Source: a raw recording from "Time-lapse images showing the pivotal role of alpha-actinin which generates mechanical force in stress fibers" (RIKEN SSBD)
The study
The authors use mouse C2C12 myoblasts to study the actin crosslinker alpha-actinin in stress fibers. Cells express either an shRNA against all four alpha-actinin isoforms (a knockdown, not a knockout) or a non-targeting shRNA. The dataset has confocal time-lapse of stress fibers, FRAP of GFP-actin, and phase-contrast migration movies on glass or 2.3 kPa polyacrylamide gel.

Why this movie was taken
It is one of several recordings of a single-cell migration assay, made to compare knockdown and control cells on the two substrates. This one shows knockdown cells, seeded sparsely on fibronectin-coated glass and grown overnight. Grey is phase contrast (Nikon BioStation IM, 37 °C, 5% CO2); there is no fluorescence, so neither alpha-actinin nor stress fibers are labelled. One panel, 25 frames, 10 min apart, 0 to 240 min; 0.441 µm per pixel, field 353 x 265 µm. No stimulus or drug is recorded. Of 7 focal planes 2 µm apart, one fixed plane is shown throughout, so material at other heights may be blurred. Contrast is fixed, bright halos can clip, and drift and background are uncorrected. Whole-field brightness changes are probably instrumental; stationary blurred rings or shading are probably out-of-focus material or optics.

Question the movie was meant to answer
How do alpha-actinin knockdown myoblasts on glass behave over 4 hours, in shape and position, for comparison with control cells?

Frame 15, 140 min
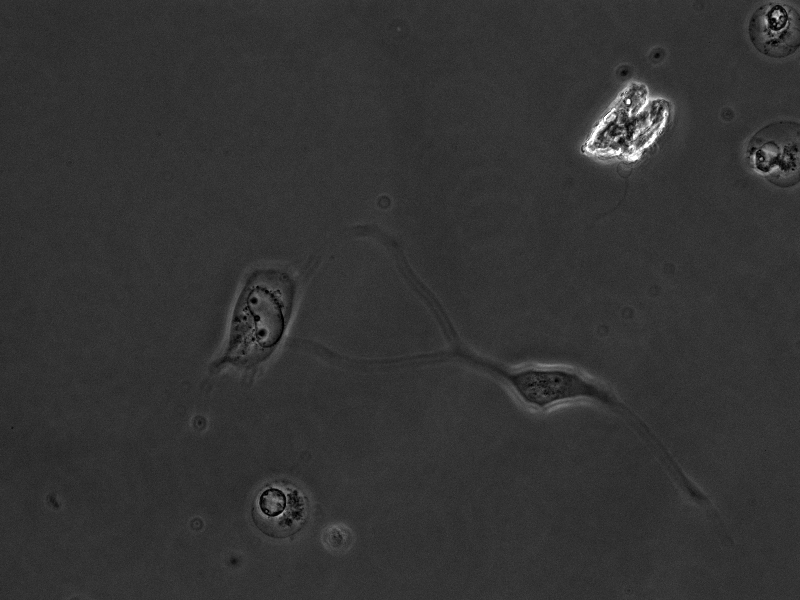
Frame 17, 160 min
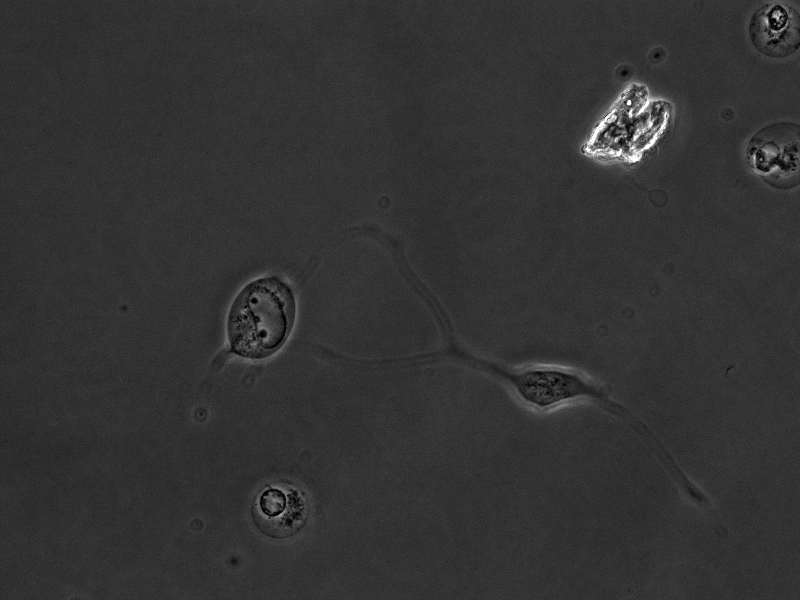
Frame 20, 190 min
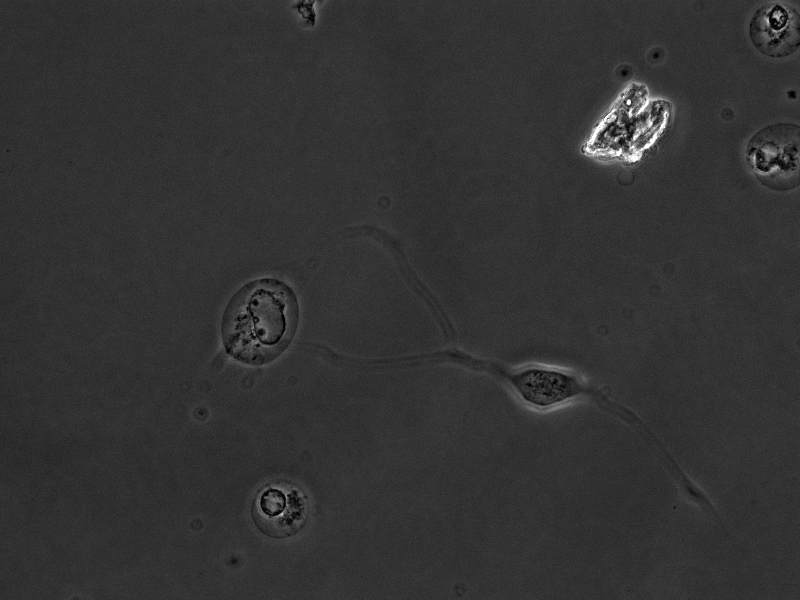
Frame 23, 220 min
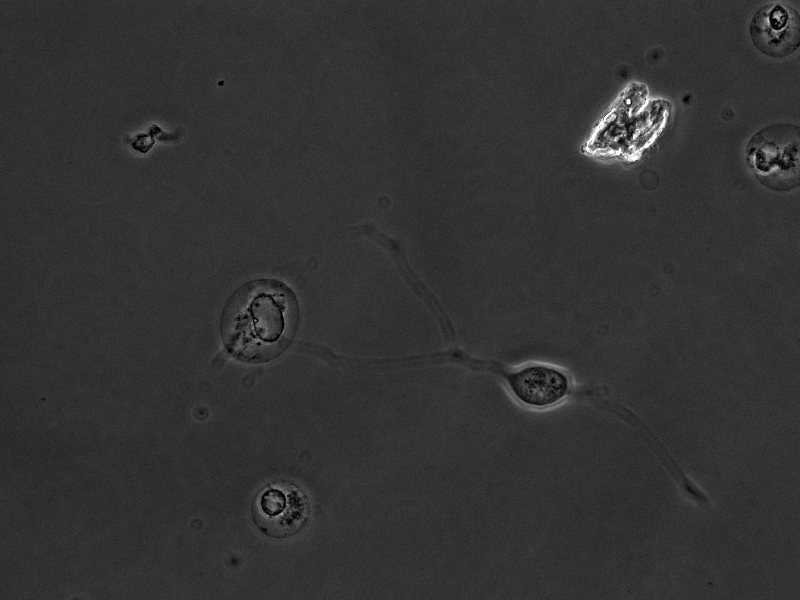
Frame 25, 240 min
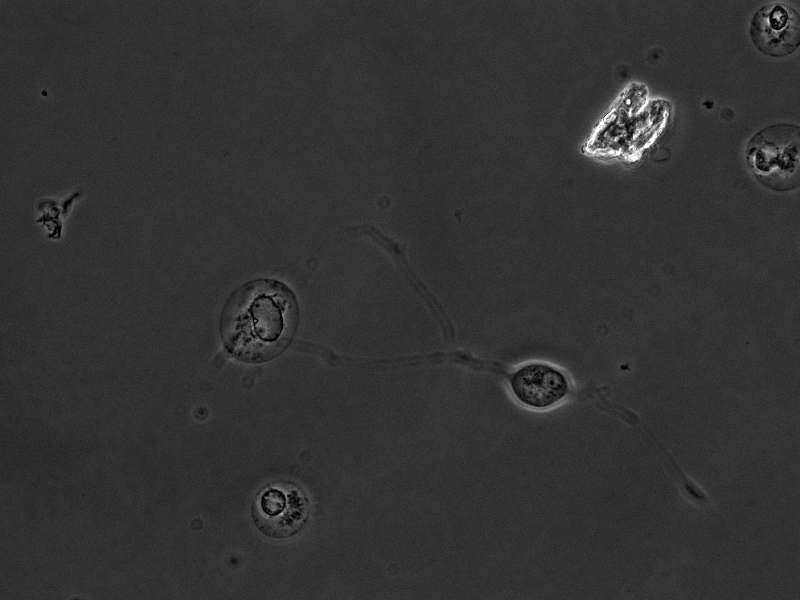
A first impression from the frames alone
Nucleus shrinks while the cell around it swells. Seen: the left cell's nucleus keeps its size through rounding, then becomes smaller and more irregular while the cell outline enlarges and its halo fades. The isolated and upper edge cells also have small sharp nuclei in pale, enlarged cytoplasm. Known: simple osmotic swelling would be expected to enlarge the nucleus too, and rounding can reduce projected nuclear area by releasing flattening. Inference: because shrinkage starts after rounding, chromatin condensation or water and protein leaving the nucleus is more likely than unflattening alone. Opposite volume changes in one cell are the least expected event here.

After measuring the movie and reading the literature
Dying cells balloon while their nuclei shrink
In one movie of muscle precursor cells, three cells that look as if they are dying swelled and turned pale, and the outlines of their nuclei shrank by about a fifth to a third, mostly after the swelling itself.

Tests first: nuclear volume, membrane integrity and chromatin state decide this claim, and none can be measured in a single phase-contrast plane without dyes. No swollen control cell was found either, and no healthy-cell baseline of nuclear area was traced.

What is seen is nuclear outline shrinkage in 3 of 3 swollen cells traced, all in one movie. The left myoblast retracts and rounds; from about 160-180 min its halo fades and its outline grows. From 170 min its nuclear outline, identified by the nucleoli within, falls from 300 to 191 um2 while the cell grows from 896 to 1036 um2, nearly all in the first 30-40 min (ellipse fit agrees on growth). Two nucleoli move from 15.5 to 12.8 um apart over frames 18-23, matching the outline. The isolated cell swells and loses most of its halo in its first 40 min, and its round nucleus goes from 117 to 75 um2, almost all after the swelling. The upper edge cell balloons over frames 7-11; its nucleus then falls a further 21%.

Thus "nucleus shrinks while the cell swells" is measured at the same time in 1 of 3 cells; the more general pattern is shrinkage during or after swelling. The first reader's statement that the nucleus kept its size through rounding is also approximate: traced area and nucleolar distance rose somewhat before the fall, partly because focus improved.

The best reading is lytic cell death with nuclear condensation. Halo loss suggests dilution or leakage through a failed membrane; this is inference. Unflattening alone is unlikely, since a nucleus in an already round cell also shrinks, but nuclear height is unknown. Showing one fixed plane of seven could mimic shrinkage if the widest section moved out of it; a sharp envelope, converging nucleoli and stable debris argue against this without excluding it. Apoptosis followed by secondary necrosis remains possible. The cause of contraction is untested.

It did not repeat in five other movies, four of which offered no swollen cell in the frames viewed. In the fifth, one knockdown cell lost its halo at frame 23 without ballooning. Nothing ties the event to alpha-actinin.

The probable source paper could not be opened. The nearest opened paper mentions nuclear shrinkage in caspase-independent death; an oncosis review and a necrosis study describe swollen nuclei. What remains is a time course in a few cells. The other recorded focal planes could first test unflattening; DNA and impermeant dyes would be needed for the rest.

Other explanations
1. Delayed unflattening of the nucleus (area falls, volume constant). For: the left cell had been spread. Against: the fall starts only after rounding, and it also occurs in the isolated, already round cell; but nuclear height is not measured, so not excluded. About 15% as the main cause.
2. Optical or focus effect: dilution of cytoplasm changes the phase image, or the widest part of the nucleus leaves the one plane shown. For: refractive contrast does change. Against: envelope stays sharp, nucleoli converge, isolated nucleus still shrinks with a nearly steady halo, debris focus steady. About 10%.
3. Apoptosis passing into secondary necrosis: a rival to primary necrosis, not to the observation. For: bleb on the upper edge cell at frame 8 and its compact nucleus. Against, for the left cell: no fragmentation or apoptotic bodies seen. About 25%, higher for the edge cells.
4. Osmotic swelling of a living cell. Against: nucleus expected to swell too (established knowledge); no recovery. Under 5%.
5. A specific effect of alpha-actinin loss. Not testable: no swollen control cell was found. About 5%.

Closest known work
Nearest opened: PMC10390482. It cites Shinzawa & Tsujimoto 2003 for iPLA2-dependent, caspase-independent death characterised by nuclear shrinkage. Same: nuclear shrinkage in non-apoptotic death. Differs: the passages read have no time course of cell and nuclear size. The 2003 paper was not read (an id tried from memory failed).
PMC11393741 (opened), oncosis review. Same: cell swelling, membrane bubbles, chromatin clumping. Differs: nucleus described as swollen, later dissolving.
PMC4629133 (opened), doxorubicin necrosis. Same: necrotic swelling. Differs: nuclear swelling.
PMC9410708 (not opened, abstract): osmotic control of nuclear size in living fission yeast; a framework only.
PMC11347286 (opened): authors' review; no overlap in passages read.
Necrotic pyknosis as a named event is recalled from memory, a lead only; the search did not return it.
Left as new: only a 10-min time course in a few untreated cells.

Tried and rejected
First cell-edge trace locked onto inner granules; replaced. Ellipse fits for the isolated cell had a wrong centre, and its edge and ray traces jump to inner structures: all discarded, so its swelling is by eye. Left-cell ellipse at frame 17 and several late upper-cell ellipses failed. Upper-nucleus trace before frame 11 discarded. The right elongated cell rounds with a rising halo (20 to 60, frames 5-25) and does not balloon, but its nucleus cannot be outlined, so it is no negative control for nuclear size. Nuclei of healthy cells in other movies were not traced, so no healthy-cell baseline was measured. Source paper and the guessed Shinzawa id were unavailable.

